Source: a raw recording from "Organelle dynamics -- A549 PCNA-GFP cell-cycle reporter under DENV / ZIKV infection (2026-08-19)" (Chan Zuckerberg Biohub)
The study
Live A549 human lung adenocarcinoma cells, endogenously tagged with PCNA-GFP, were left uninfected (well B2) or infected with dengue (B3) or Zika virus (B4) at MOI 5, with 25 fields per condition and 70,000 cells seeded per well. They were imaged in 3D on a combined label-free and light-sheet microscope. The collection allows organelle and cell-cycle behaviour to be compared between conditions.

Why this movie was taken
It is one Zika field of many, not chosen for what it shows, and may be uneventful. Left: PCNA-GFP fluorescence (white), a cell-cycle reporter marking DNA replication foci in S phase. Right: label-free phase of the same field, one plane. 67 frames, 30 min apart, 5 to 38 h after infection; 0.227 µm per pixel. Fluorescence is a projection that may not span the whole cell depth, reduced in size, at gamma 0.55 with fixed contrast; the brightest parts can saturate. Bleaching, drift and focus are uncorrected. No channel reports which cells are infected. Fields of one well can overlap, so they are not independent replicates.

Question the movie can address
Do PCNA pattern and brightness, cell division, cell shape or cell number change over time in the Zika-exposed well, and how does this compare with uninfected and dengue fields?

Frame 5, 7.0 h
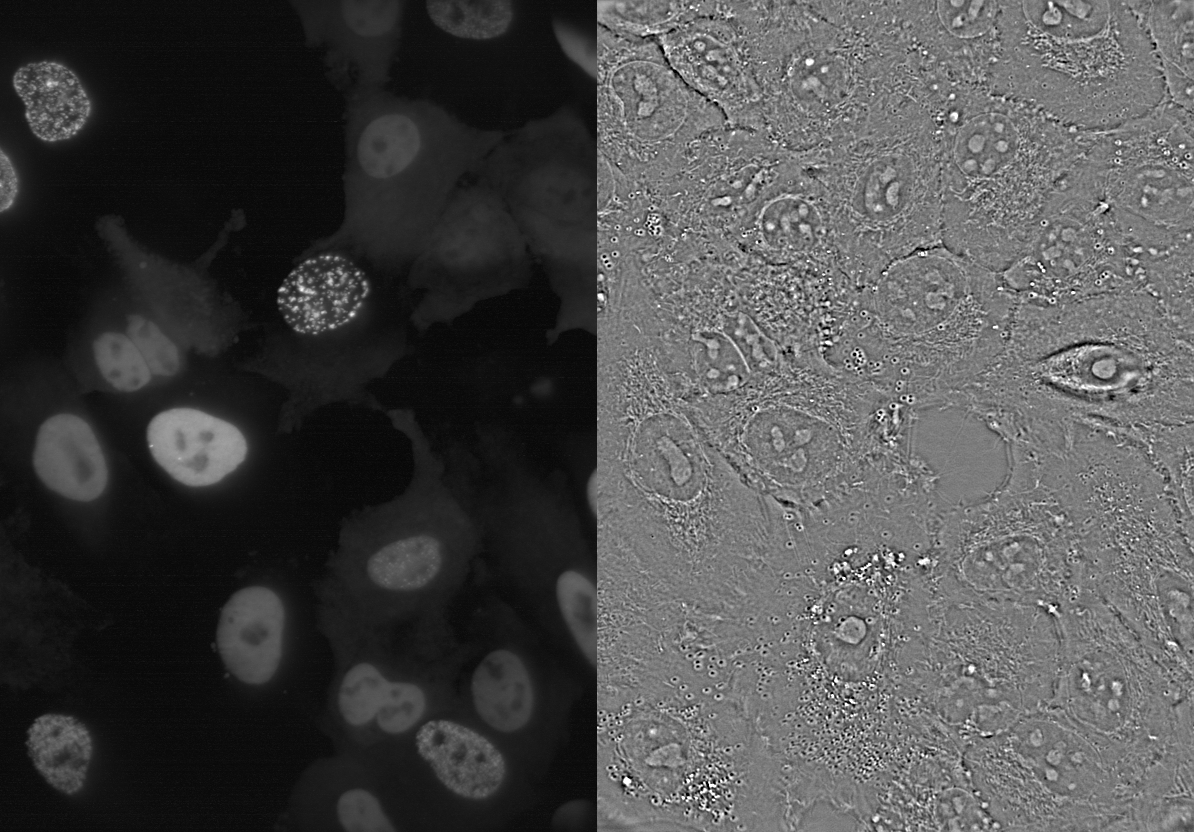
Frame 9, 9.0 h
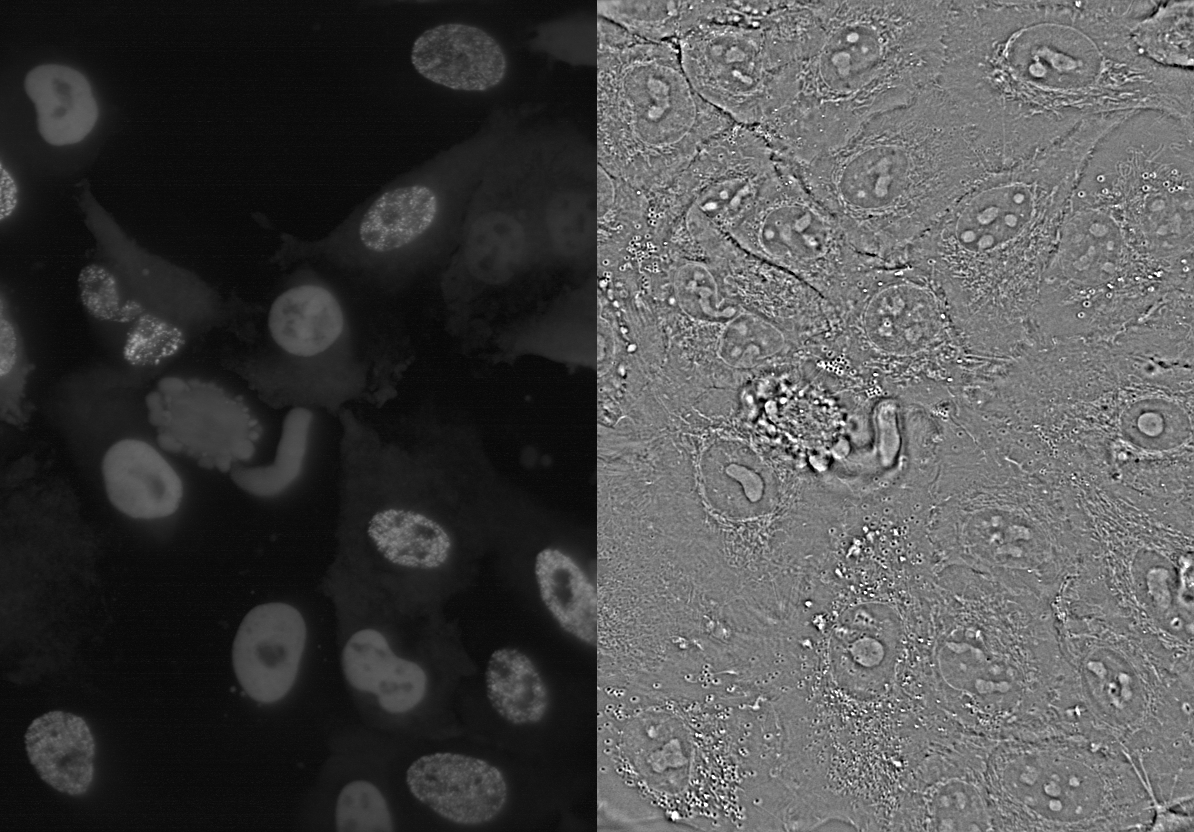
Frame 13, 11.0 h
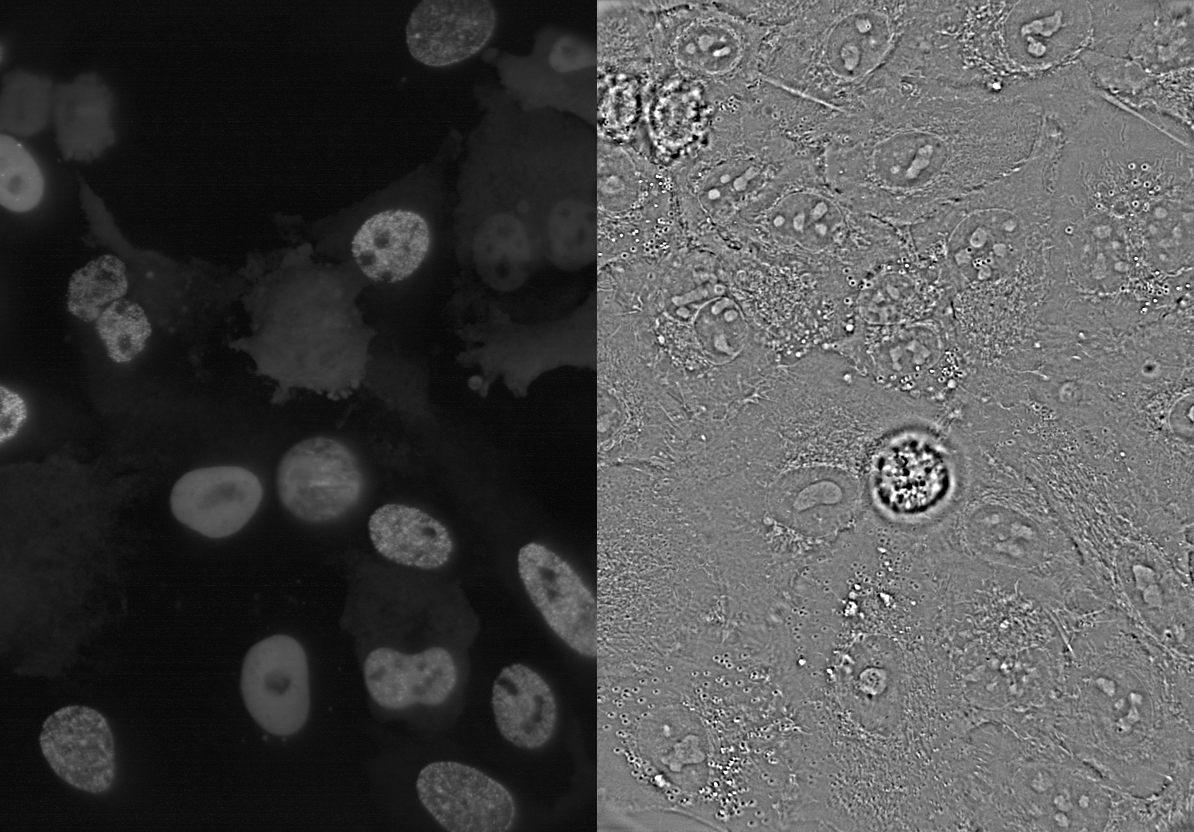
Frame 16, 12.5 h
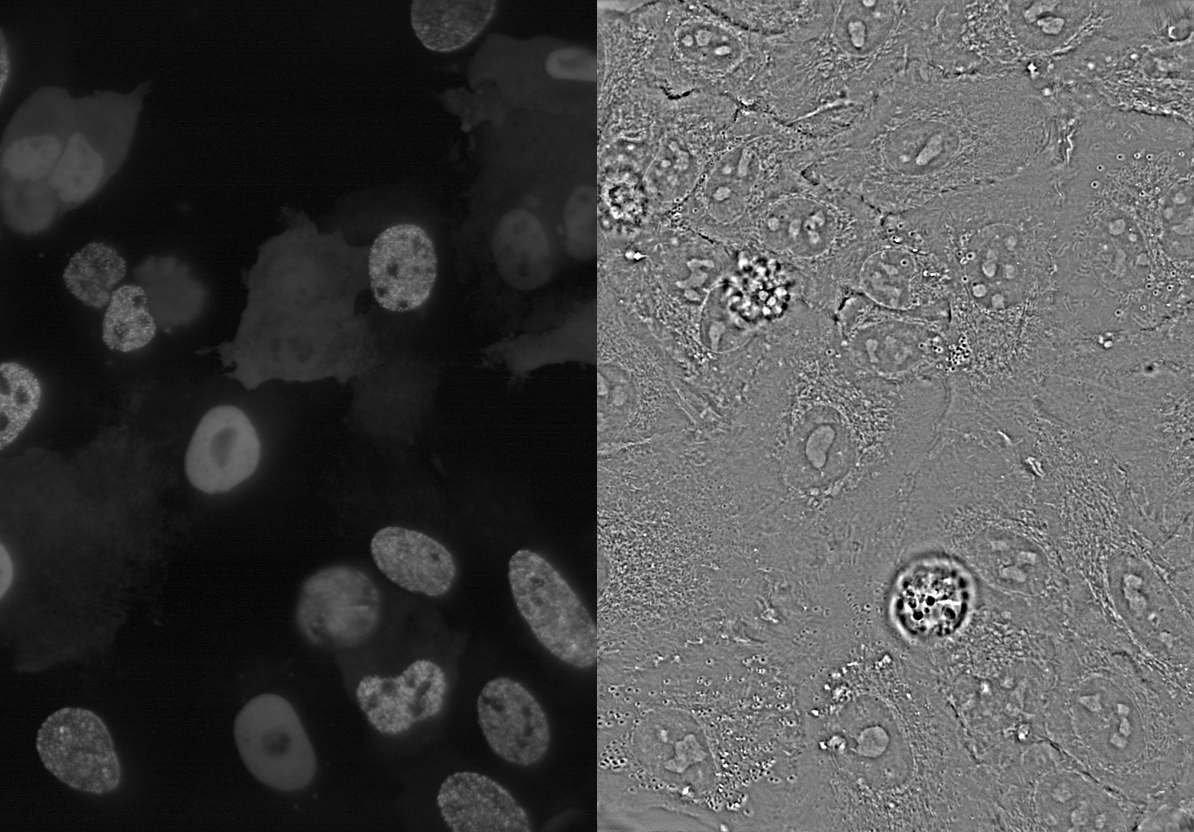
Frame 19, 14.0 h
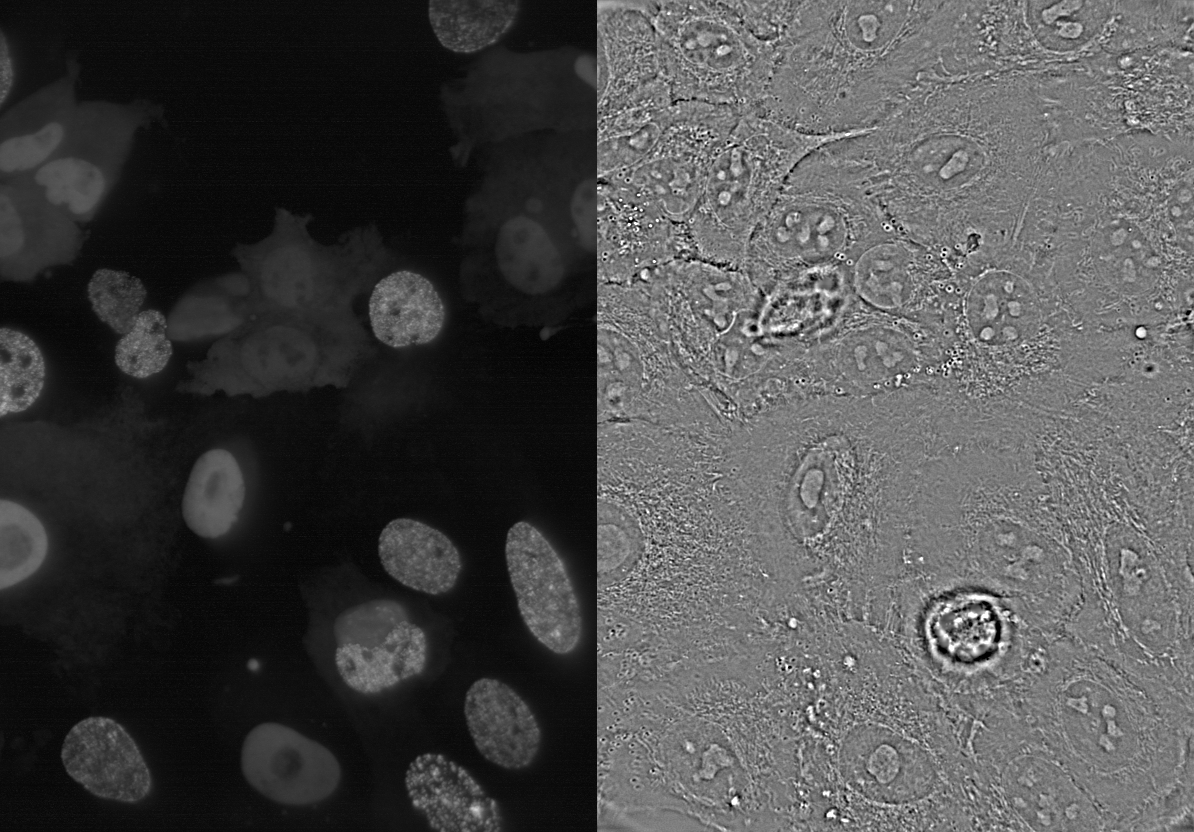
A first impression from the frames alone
One nucleus may hold PCNA foci for about 30 h, roughly twice as long as its neighbours. Seen: the flat-cell nucleus that is smooth at 5.0-6.5 h and gains fine foci by 7.0 h can be followed through the sampled frames beside the sphere, beside the lobed nucleus, past that cell's death and on to 35-38 h. In every sampled frame it still carries foci. The foci become sparser after about 29 h, are few by 35-37 h and are almost gone at 38 h. The notes record its S entry at 7.0 h and later call it 'out of step', but never join the two. Other nuclei give about 15-16.5 h: the lower-left one (about 5.5 to 22 h), the one below the dead lobed cell (about 8.5 to 24 h) and the oval one (15-15.5 to about 31 h). One uninfected nucleus took nearly 20 h. Inference: replication may be very slow (fork slowing, nucleotide limitation, checkpoint), may be re-replication or endocycling without mitosis, or clamps may be retained after synthesis. This cell also survives while several neighbours die, so slow replication and survival may be linked.

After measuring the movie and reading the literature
One nucleus replicates for 30 hours and fades
In a Zika-exposed culture one lung-cell nucleus kept its DNA-replication spots for about 30 hours, against 12 to 20 hours in seven uninfected nuclei, and the spots faded slowly instead of ending in a bright burst and sudden stop; whether the virus caused this is not shown.

Three tests the causal claim needs could not be run: an infection marker, late nucleotide labelling and DNA content. What follows on cause is inference.

A cell copying its DNA shows PCNA as spots whose layout changes in a fixed order. I asked whether one nucleus in a Zika-exposed field keeps its spots for 30 hours.

It does. I viewed every frame, and two trackers followed the same nucleus throughout. It is smooth until 6.5 h, gains spots at 7.0 h and stays above threshold until 37 h: 30.5 h, or 29 h with a stricter end rule. A few spots remain at 38 h. There is no swap, smooth gap or division, and the pattern runs through its order once. This is one stretched S phase.

Seven uninfected S phases with both ends seen took 12.5 to about 20 h; two neighbours took 15.5 and about 16 h. The ending also differs. Twelve of 12 uninfected nuclei built to a strong late peak (0.45-0.64) and lost it within an hour. This nucleus reached 0.30 and dimmed over about nine hours, with PCNA at 0.77 of its early value. That slow ending is seen in one nucleus only. Four of four other Zika-well nuclei with a measured end finished in 0.5-1.5 h, so it is not general to the well. A dengue-well nucleus lost PCNA (0.70) yet ended sharply, so falling PCNA alone does not explain it.

Long spots recur: in the other Zika field two touching nuclei entered S at 6.5 h and still held spots when they died at about 36.5 h. That makes 3 of 14 Zika-well nuclei with seen S entry, two events, against 0 of 7 uninfected. These numbers are too small to separate the wells.

The images are projections that may not span the cell, and neighbouring cytoplasm lies over or beside this nucleus late on; its outline leaked in some frames and intensities were not background-subtracted. Haze lowers measured texture and could exaggerate the weak, slow ending. It could not create resolved spots, so it does not produce the duration.

Infection is a slight favourite over a spontaneously slow cell (0.45 against 0.4). Zika-infected A549 cells are reported to carry the translation-attenuating mark p-eIF2alpha, in 30-40% of cells. The suggested survival link is not supported: the pair died.

No paper comes with the data. The nearest work opened shows S arrest with fewer late PCNA patterns during parasite infection, in fixed cells. What is left as new is live single-nucleus timing. A Zika paper on DNA damage in progenitors could not be read. Scoring all 75 fields with an infection marker and late EdU would decide.

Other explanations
1. Spontaneous or light-induced slow S in a damaged cell, unrelated to virus (about 0.4). For: one nucleus among many; two uninfected nuclei took about 18 and 20 h, so length varies; replication rate fluctuates in unperturbed cells. Against: 0 of 7 uninfected beyond about 20 h; second event in another Zika field. Dim PCNA alone is insufficient: uninfected B2_0036#4 is as dim (0.106 against 0.127) and takes 12.5 h.
2. Clamps retained after synthesis stopped, at least in the tail (about 0.3; compatible with either cause). For: slow tail, falling PCNA. Against: pattern order keeps evolving. Needs late EdU; cannot be run here.
3. Re-replication or endocycling (about 0.05). Against: one early-to-late sequence, no gap, area only 1.2x. DNA content not measured.
4. Identity swap (<0.02): excluded by two trackers and every frame.
5. Projection, haze, focus or bleaching creating the long foci (<0.03): resolved foci are visible throughout. These can however exaggerate the weak, slow ending (about 0.2 that they account for much of it).
6. First reader's survival link: not supported. The pair with equally long foci died in S; n is too small to test.

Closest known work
Nearest opened: PMC9469085 (passages). Neospora-infected bovine endothelial cells arrest in S with fewer late-S PCNA patterns at 24 and 32 h. Same: infection, PCNA sub-stages, poor entry to late S. Differs: parasite, fixed cells, population fractions. Left as new: live timing of one nucleus in a Zika well, about 30 h with a gradual ending.
PMC9093132 (passages): Zika in neural progenitors, DNA damage without ATM/ATR-Chk activation and unscheduled mitosis; no S-length measurement in passages read. It points to a different outcome from slow S.
PMC6798117 (Hammack 2019; not in the open collection; not read): Zika DNA-damage response in neural progenitors. From memory it reports S-phase arrest, which would reduce novelty; a lead only.
PMC13288479 (passages): Zika-infected A549, p-PERK and p-eIF2alpha at 24 hpi; p-eIF2alpha in only 30-40% of cells; possible mechanism.
PMC9606669 (passages): Zika in A549, DNA-PKcs; not cell-cycle timing.
PMC6436092 (passages): spontaneous replication stress tunes S speed without infection; supports rival 1.
PMC5464964 (passages): endogenous PCNA live reporter; method.
PMC9937006 (abstract only): coronavirus polymerase and S arrest; different virus.

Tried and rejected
Identity swap at 11-14 h and 22-24 h: rejected in every frame. Hidden smooth G2 or mitosis: none. Nuclear area as DNA-content proxy: overlaps uninfected range. Automatic S lengths corrected by eye: B2_0041#15 (false early onset), B4_0099#14 (last frames after death), main #130 (track starts after onset, so 14 h became about 16 h). Dengue #8/#13: diffuse cytoplasm and fading ends, not timed. B4_0099#16 track breaks at 23.5 h; followed by eye afterwards. B4_0099#194 keeps weak texture from track start at 20.5 h to the end, seems by eye to start at about 14 h, and fades; possible further case, not counted. Field overlap with B4_0099: small-corner correlations at inconsistent shifts, so no evidence of shared cells, not formally excluded. Not done: background-subtracted texture, death-censored survival curve, scoring of the remaining fields.

